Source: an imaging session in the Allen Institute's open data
# A motor cortex neuron loosened from its ensemble during easy success, then rejoined it

For a minute and a half, a mouse moved a water spout with a single neuron in its motor cortex and never failed. The neuron was almost continuously active, and only loosely tied to the four cells that had shared its bursts at rest. Then the experimenter slowed the spout almost threefold. Over the next 18 minutes the neuron showed no improvement. It rejoined its old companions, and most rewards came with a large shared burst that the circuit had already produced before the task began.

That burst has an internal order. A separate group of cells climbs for about a second beforehand, then dips briefly as the bursting cells take off, while two other cells are turned down. The same order appears at rest, with no water at stake. When the burst came, the mouse usually drank. When it stayed away, for up to two minutes at a time, the mouse got nothing.

## The circuit and the task

Layer 2/3 of motor cortex is a recurrent network of excitatory and inhibitory neurons that helps to prepare and shape movement. A brain–computer interface asks how finely an animal can steer this network, by making reward depend on one chosen cell, the conditioned neuron. In other work with this task, mice raised that neuron's activity within tens of trials while most neighbours changed little (Daie and colleagues, 2026, preprint).

Here a seven-month-old female mouse was imaged 120 µm deep in primary motor cortex, in upper layer 2/3. A virus delivered the calcium indicator jGCaMP8s under a promoter active in both excitatory and inhibitory neurons. The mouse also carried a transgene for a second indicator, and the types of the recorded cells are unknown. Twenty-three distinct cells, picked by the experimenter, were followed at 58 frames per second. Activity is given as ΔF/F, the percentage by which a cell is brighter than its own quiet level. Changes in it are given in percentage points.

Each trial began with the spout withdrawn and a tone. Whenever the conditioned neuron's fluorescence exceeded a threshold, the spout stepped towards the mouth, faster for brighter signals. Thirteen steps within ten seconds brought it to the position where a lick released water. After a reward, the next trial waited until the neuron was quiet again.

The session had three parts: nearly three minutes of rest, an easy block of 10 trials, and a hard block of 84 completed trials. In the hard block the same activity moved the spout about 2.7 times less. Both the threshold and the level for full speed were lowered by 5% about six minutes into that block.

## Sustained activity gave way to bursts and lapses

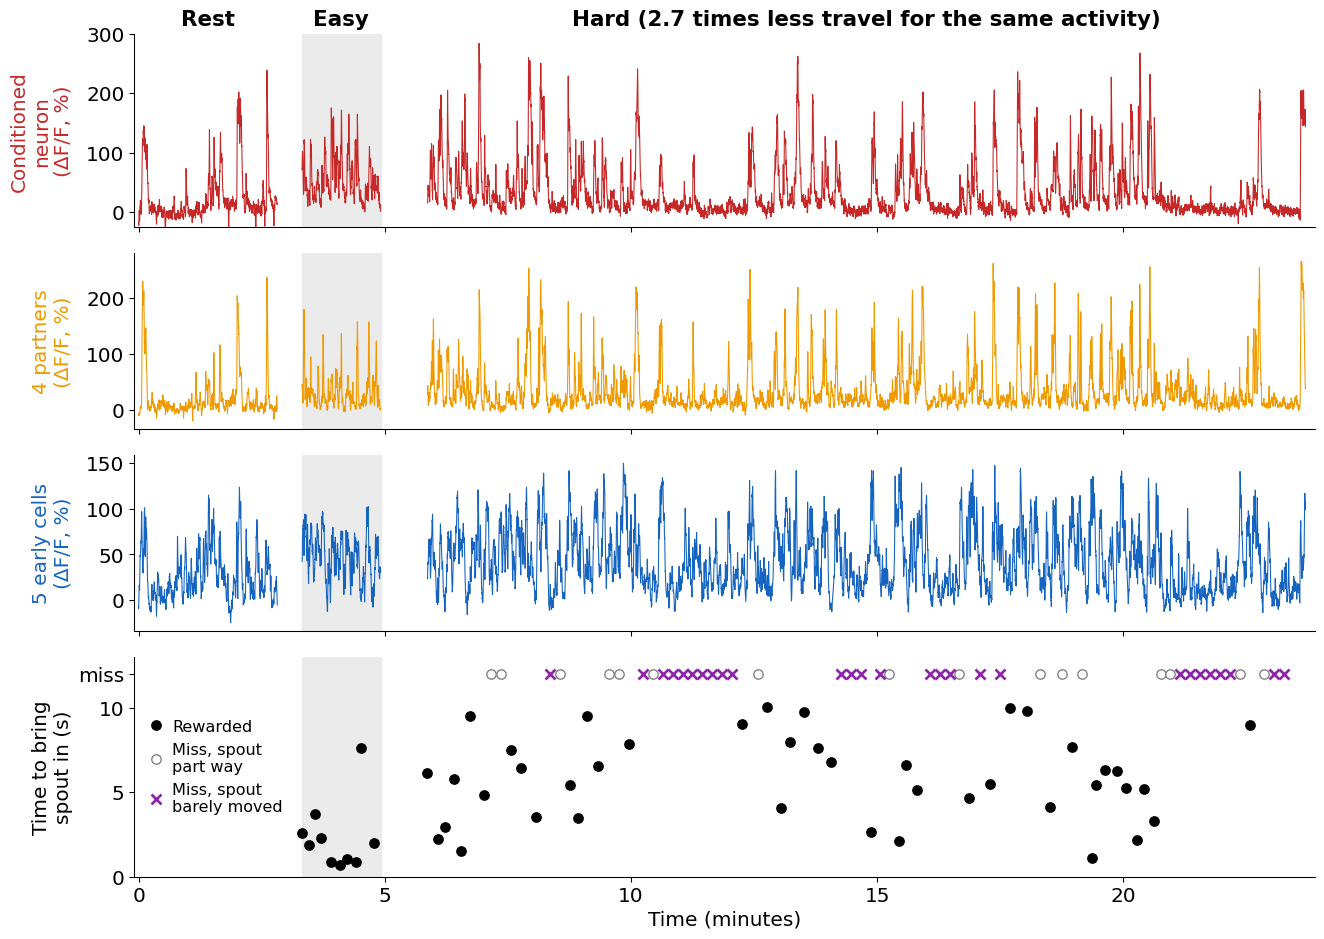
*The whole session. The conditioned neuron and its partners alternate between runs of bursts and long silences. In the hard block, the silences are the runs of missed trials.*

In the easy block the conditioned neuron delivered the spout on all 10 trials, in a median of 1.9 s. In the hard block it succeeded on the first seven trials but on only 41 of 84 overall, in a median of 5.8 s. Successive thirds of that block held 15, 13 and 13 successes, and the successful trials grew no faster. The neuron's average activity while it controlled the spout was 36% in the first third and 26% in the last.

Chance is not far below this performance. Applied to the neuron's handful of resting bursts, the hard rule would have paid out in about 36% of ten-second windows, against the 49% achieved. The easy rule would have paid in about 41%, against 100%.

That early success came from sustained activity rather than good timing. The neuron was above threshold for 80% of the easy block, against 25% of rest, and trials started at random moments would have succeeded just as quickly. The same activity, including what followed rewards, would have met even the hard rule in over 90% of windows. Success fell mainly because this activity did not last.

Most failures were not near misses. On 27 of the 43 missed trials the spout took four steps or fewer, and the neuron averaged just 7% above its quiet level. Only 9 of the 43 would have succeeded even under the easy rule. Failures also came in runs: a success followed 63% of successes but only 33% of misses, more streakiness than shuffled trial orders produce (p = 0.004). One lapse lasted ten trials, and the session ended with 12 misses in 13.

A fading signal does not explain the lapses. The neuron's resting brightness drifted down only slightly, its bursts did not shrink, and success returned after the first long lapse. The quiet was also widespread, with 22 of the 23 cells less active on the silent trials than on the way to a reward.

The likely cause is a slow change in the animal's state, since the neuron also went over a minute without a large burst at rest. Mice in other tasks switch between engaged and disengaged periods that track arousal and movement (Hulsey and colleagues, 2024). Here a lapse could also sustain itself, because a silent neuron barely moves the spout and so gives the mouse almost nothing to learn from. This mouse still collected each reward promptly, a median of 0.1 s after the spout arrived in the hard block.

## The conditioned neuron belonged to a ready-made ensemble

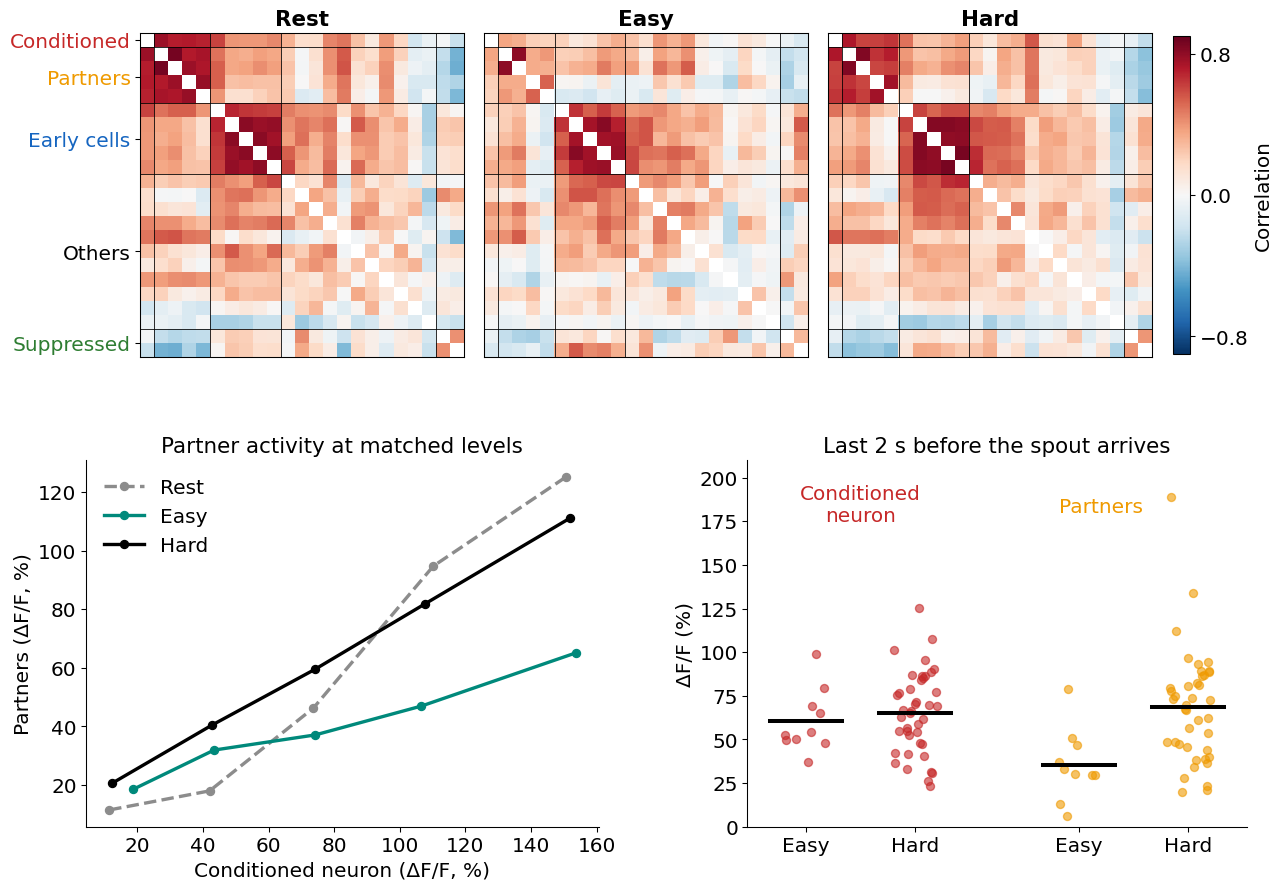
*Top: correlations between all pairs of cells in each part of the session. Bottom: when the conditioned neuron was strongly active, its partners followed less in the easy block. At low levels the easy block does not stand out.*

At rest the cells fell into two tight groups of five, plus a looser remainder. The first group was the conditioned neuron and four cells, called its partners here. They were quiet most of the time and then erupted together for several seconds, reaching two to three times their quiet brightness. The conditioned neuron's correlation with its partners averaged 0.72. Three large bursts supplied much of this, and outside them it was 0.38.

The second group, called the early cells for reasons given below, fluctuated almost continuously. Its members correlated with one another at 0.73, but with the first group at only 0.36.

Both groups, identified from rest alone, were still there in the hard block. The conditioned neuron correlated with its partners at 0.65, and the early cells with one another at 0.72. Across all 253 pairs of cells, the pattern of correlations in the hard block matched the resting pattern at 0.92. Nor was the conditioned neuron singled out on the way to a reward. In the last second before the spout arrived, 19 of the 23 cells were significantly more active than a few seconds earlier, and four rose at least as much as it did.

The ensemble is unlikely to be one cell seen several times, since its members' frame-to-frame noise was independent. Nor is it a glow spread over the whole field, since other cells stayed flat or dimmed during its bursts. Shared input, mutual excitation or both could bind it. Its activity tracked small shifts of the brain, with a correlation of about 0.5 at rest and in the hard block, so the bursts may accompany body movements. Preserved correlations are a familiar result of short-term interface learning, and are usually taken to mean that the brain reuses activity patterns it can already make.

## In the easy block, the ensemble loosened

The easy block is the exception, and the surprise of the session. There the conditioned neuron was at its most active, averaging 56% against 24% at rest and 36% in the hard block. Yet its correlation with its partners fell to 0.28. In equally long stretches of the hard block where the neuron was comparably variable, that correlation never fell below 0.49. The partners also loosened among themselves, from 0.77 at rest to 0.45, although one pair stayed tight. The early cells stayed together, at 0.69, so the change was not a general loss of signal quality.

The easy block lacked the very largest bursts, but that is not the whole explanation. At moments when the conditioned neuron stood at about 110%, its partners averaged 95% at rest, 47% in the easy block and 82% in the hard block.

The same contrast appears in the two seconds before the spout arrived. The conditioned neuron reached nearly the same level under both rules, 60% and 65% (p = 0.45). Its partners, which were not wired to the spout, doubled from 35% to 68% (p = 0.002). They had not dropped out of the easy block, however. They peaked at 68% to 189% around each of its ten rewards, and in the last half second before arrival the gap narrowed to 61% against 87%.

The brain also moved more in the hard block, though only along one axis. Around each reward it shifted about 1.7 µm, against 0.5 µm in the easy block, although the mouse licked about equally often (11 and 12 licks in three seconds). Measured motion does not account for the coupling: with displacement discounted, the correlations across rest, easy and hard were still 0.64, 0.24 and 0.53.

The conditioned neuron may therefore be reachable by two routes, one fairly selective and one that recruits the whole ensemble, perhaps with a forceful body movement. The selective route need not have been a strategy. Five of the six large peaks that the neuron made without its partners in the easy block fell between trials, when they earned nothing. That block was also brief and came first, so fresh thirst and high arousal could have produced the loosening as readily as the rule did.

## A second group rises first

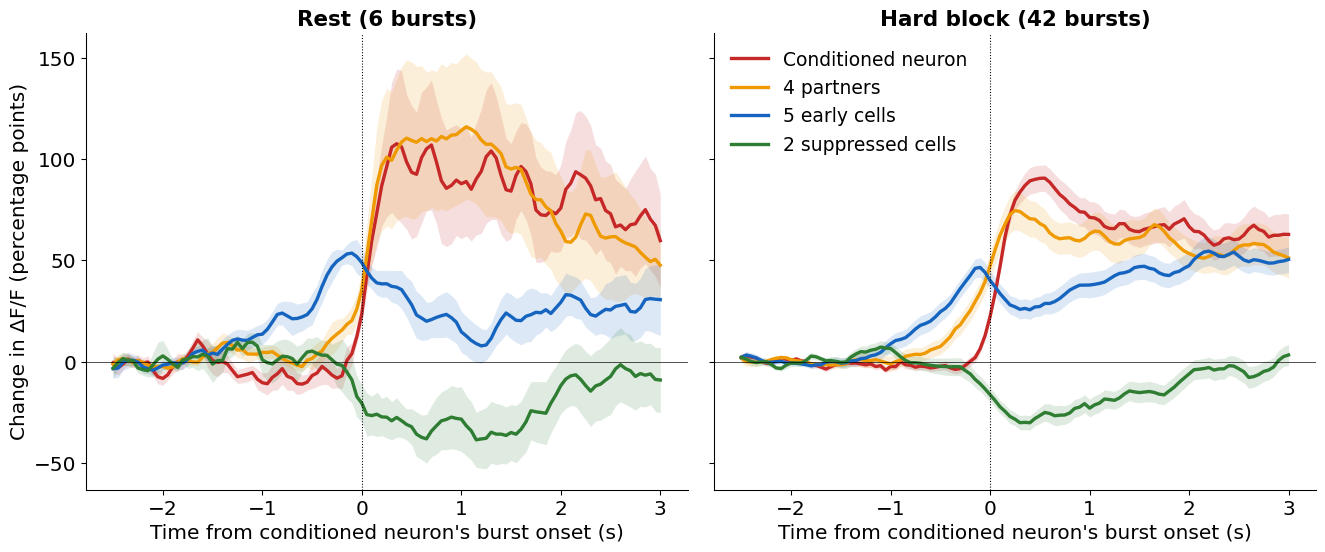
*Average activity around the start of the conditioned neuron's bursts, with standard errors. The same order of events appears at rest and in the hard block.*

The conditioned neuron's bursts began abruptly, but the circuit gave warning. Over the preceding second the early cells climbed by 40 points, rising before 38 of the 42 bursts that started from quiet in the hard block (p < 0.001 against randomly shifted times). They reached half their rise 0.62 s before the conditioned neuron did (95% interval, 0.49 to 0.87 s). The partners led it by only 0.16 s. The first lick followed a median of 1.6 s after burst onset, though licks registered only once the spout was within reach.

Then, just as the ensemble took off, the early cells dipped. They lost 16 points in about half a second and fell in 35 of the 42 bursts. Four of the five showed this dip individually. Much of it is the ordinary ending of a surge, since similar climbs with no burst were followed by a fall of about 10 points. During bursts the fall was somewhat steeper, but the early cells stayed about 26 points above their starting level and then climbed again.

The sequence did not need the task. At rest the early cells climbed before all six bursts, by 49 points and with a lead of about 0.6 s, and they dipped in five. In the hard block the pattern held for the 15 bursts with no tone, spout step or lick just beforehand. It was weak and not significant in the five isolated bursts of the easy block, too few to establish a difference.

The climb made a burst more likely without guaranteeing one. Of 37 surges in the early cells that began while the conditioned neuron was quiet, 15 were followed by a burst within two seconds. That is 41%, against 12% for arbitrary quiet moments.

The identity of these cells is a guess. Continuous, tightly shared activity would suit inhibitory interneurons that pool input from many neighbours. In visual cortex, parvalbumin and VIP interneurons are strongly coupled to the surrounding network (Knoblich and colleagues, 2019). If the early cells are inhibitory, their climb may report excitation building around them. They could equally be excitatory cells carrying a signal that precedes movement. Their dip is unlikely to be what starts the burst, because the partners were already rising before it began.

## Two cells are turned down during the burst

Two further cells were steadily active between bursts and dropped when the ensemble fired. Together they lost 30 points in the hard block, falling in 36 of 42 bursts. They lost 35 points at rest, falling in all six. They recovered over about two seconds. They were picked out from the hard block, so their behaviour at rest is a separate confirmation.

A cell can dim simply because the brain slides it out of view, but these two followed the ensemble and not the displacement. With the ensemble quiet, they averaged 42% when the brain was in place and 53% when it was shifted. During strong ensemble activity they averaged 7% and 0% in the same two conditions. Very brief jolts could have escaped this comparison, since brain position was sampled only about once a second.

The simplest mechanism is that the burst recruits local inhibition, which falls on cells outside the ensemble. These cells might instead lose an input that is present only while the animal holds still. Either way, the burst is more than a general rise, with a few cells giving way as most come on.

## The start of a trial reaches the early cells but not the conditioned neuron

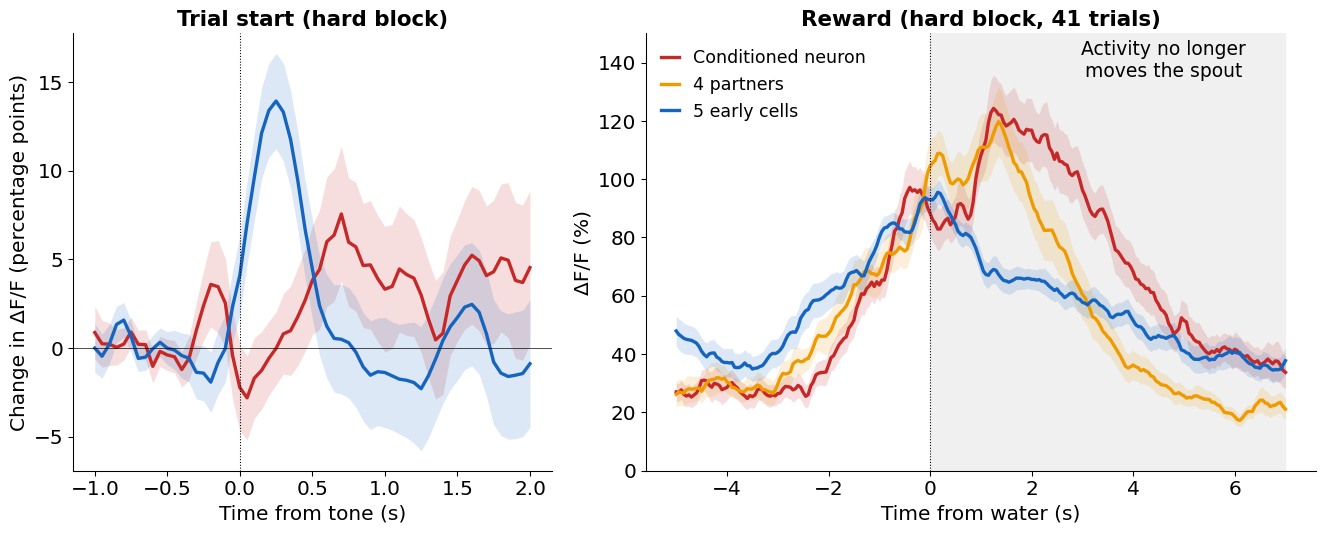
*Left: the start of a trial briefly excites the early cells. Right: the conditioned neuron is most active after the water has been delivered. Shaded bands are standard errors.*

The start of a trial excited 9 of the 23 cells, including four of the five early cells, and suppressed one. The strongest response, 26 points, came from a cell in neither group. The early cells rose by 10 points on average over the first half second, peaked about a quarter of a second after the tone, and were back at baseline within a second. The spout withdrew just before the tone, so sound, touch and a startle may all contribute.

This response did not adapt over 18 minutes, measuring 8, 12 and 11 points in successive thirds of the hard block. On the silent missed trials it averaged 4 points and was not reliably detectable, though it did not differ significantly from the response on successful trials.

The conditioned neuron changed by less than 1 point in the first half second, and a 5-point rise in the next was not significant. Its partners responded weakly at most. Only 2 of the 41 successes in the hard block came within two seconds of the tone. The rest were spread fairly evenly over the remaining eight.

Conditioned neurons in this task are usually chosen for weak responses to trial start, so the initial lack of one is expected. None developed over the hard block. The signal arrived in the very cells that precede bursts, but at about a quarter of the size of their pre-burst climb. It may simply have been too weak to tip the ensemble over. Daie and colleagues propose that learning works through a different signal, preparatory activity present before the tone, which is rerouted towards the conditioned neuron.

## Most of the burst came too late to count

In the hard block, 71% of the conditioned neuron's above-threshold signal came after the spout had already arrived, in periods that made up 28% of the time. Only 25% came while it could move the spout. The neuron's average activity peaked about 1.3 s after the water. On 28 of 41 successful trials its peak after the reward exceeded any peak on the way to it, with medians of 183% and 130% (p = 0.003).

This looks like a reward response, but much of it need not be one. Four resting bursts were large enough to have earned water, and in those, 54% to 85% of the signal came after the spout would have arrived. The burst lasts several seconds, and the task uses only its beginning. A second rise of about 34 points, roughly a second after the water, may reflect drinking or a postural adjustment. Ensemble activity after a reward was unrelated to the number of licks.

The overshoot had a cost. Because the next trial waited for the neuron to fall quiet, larger bursts meant longer waits, which had a median of 7 s and reached 14 s, against a fixed minimum of about 3.5 s. A burst that outlasts its use could reflect self-sustaining recurrent activity or a movement that runs to completion.

## What this session adds

These are 23 hand-picked cells in one mouse, without measurements of pupil or limbs, so the fractions describe this sample and the mechanisms remain hypotheses. Within those limits, the session shows that a neuron's coupling to its companions can change within minutes. The same cell shared large bursts with an ensemble at rest, was loosely tied to it during easy success, and was tightly bound again in the hard block. Returning to the easy rule late in a session, while tracking the body, would test whether difficulty or the animal's state sets that coupling.

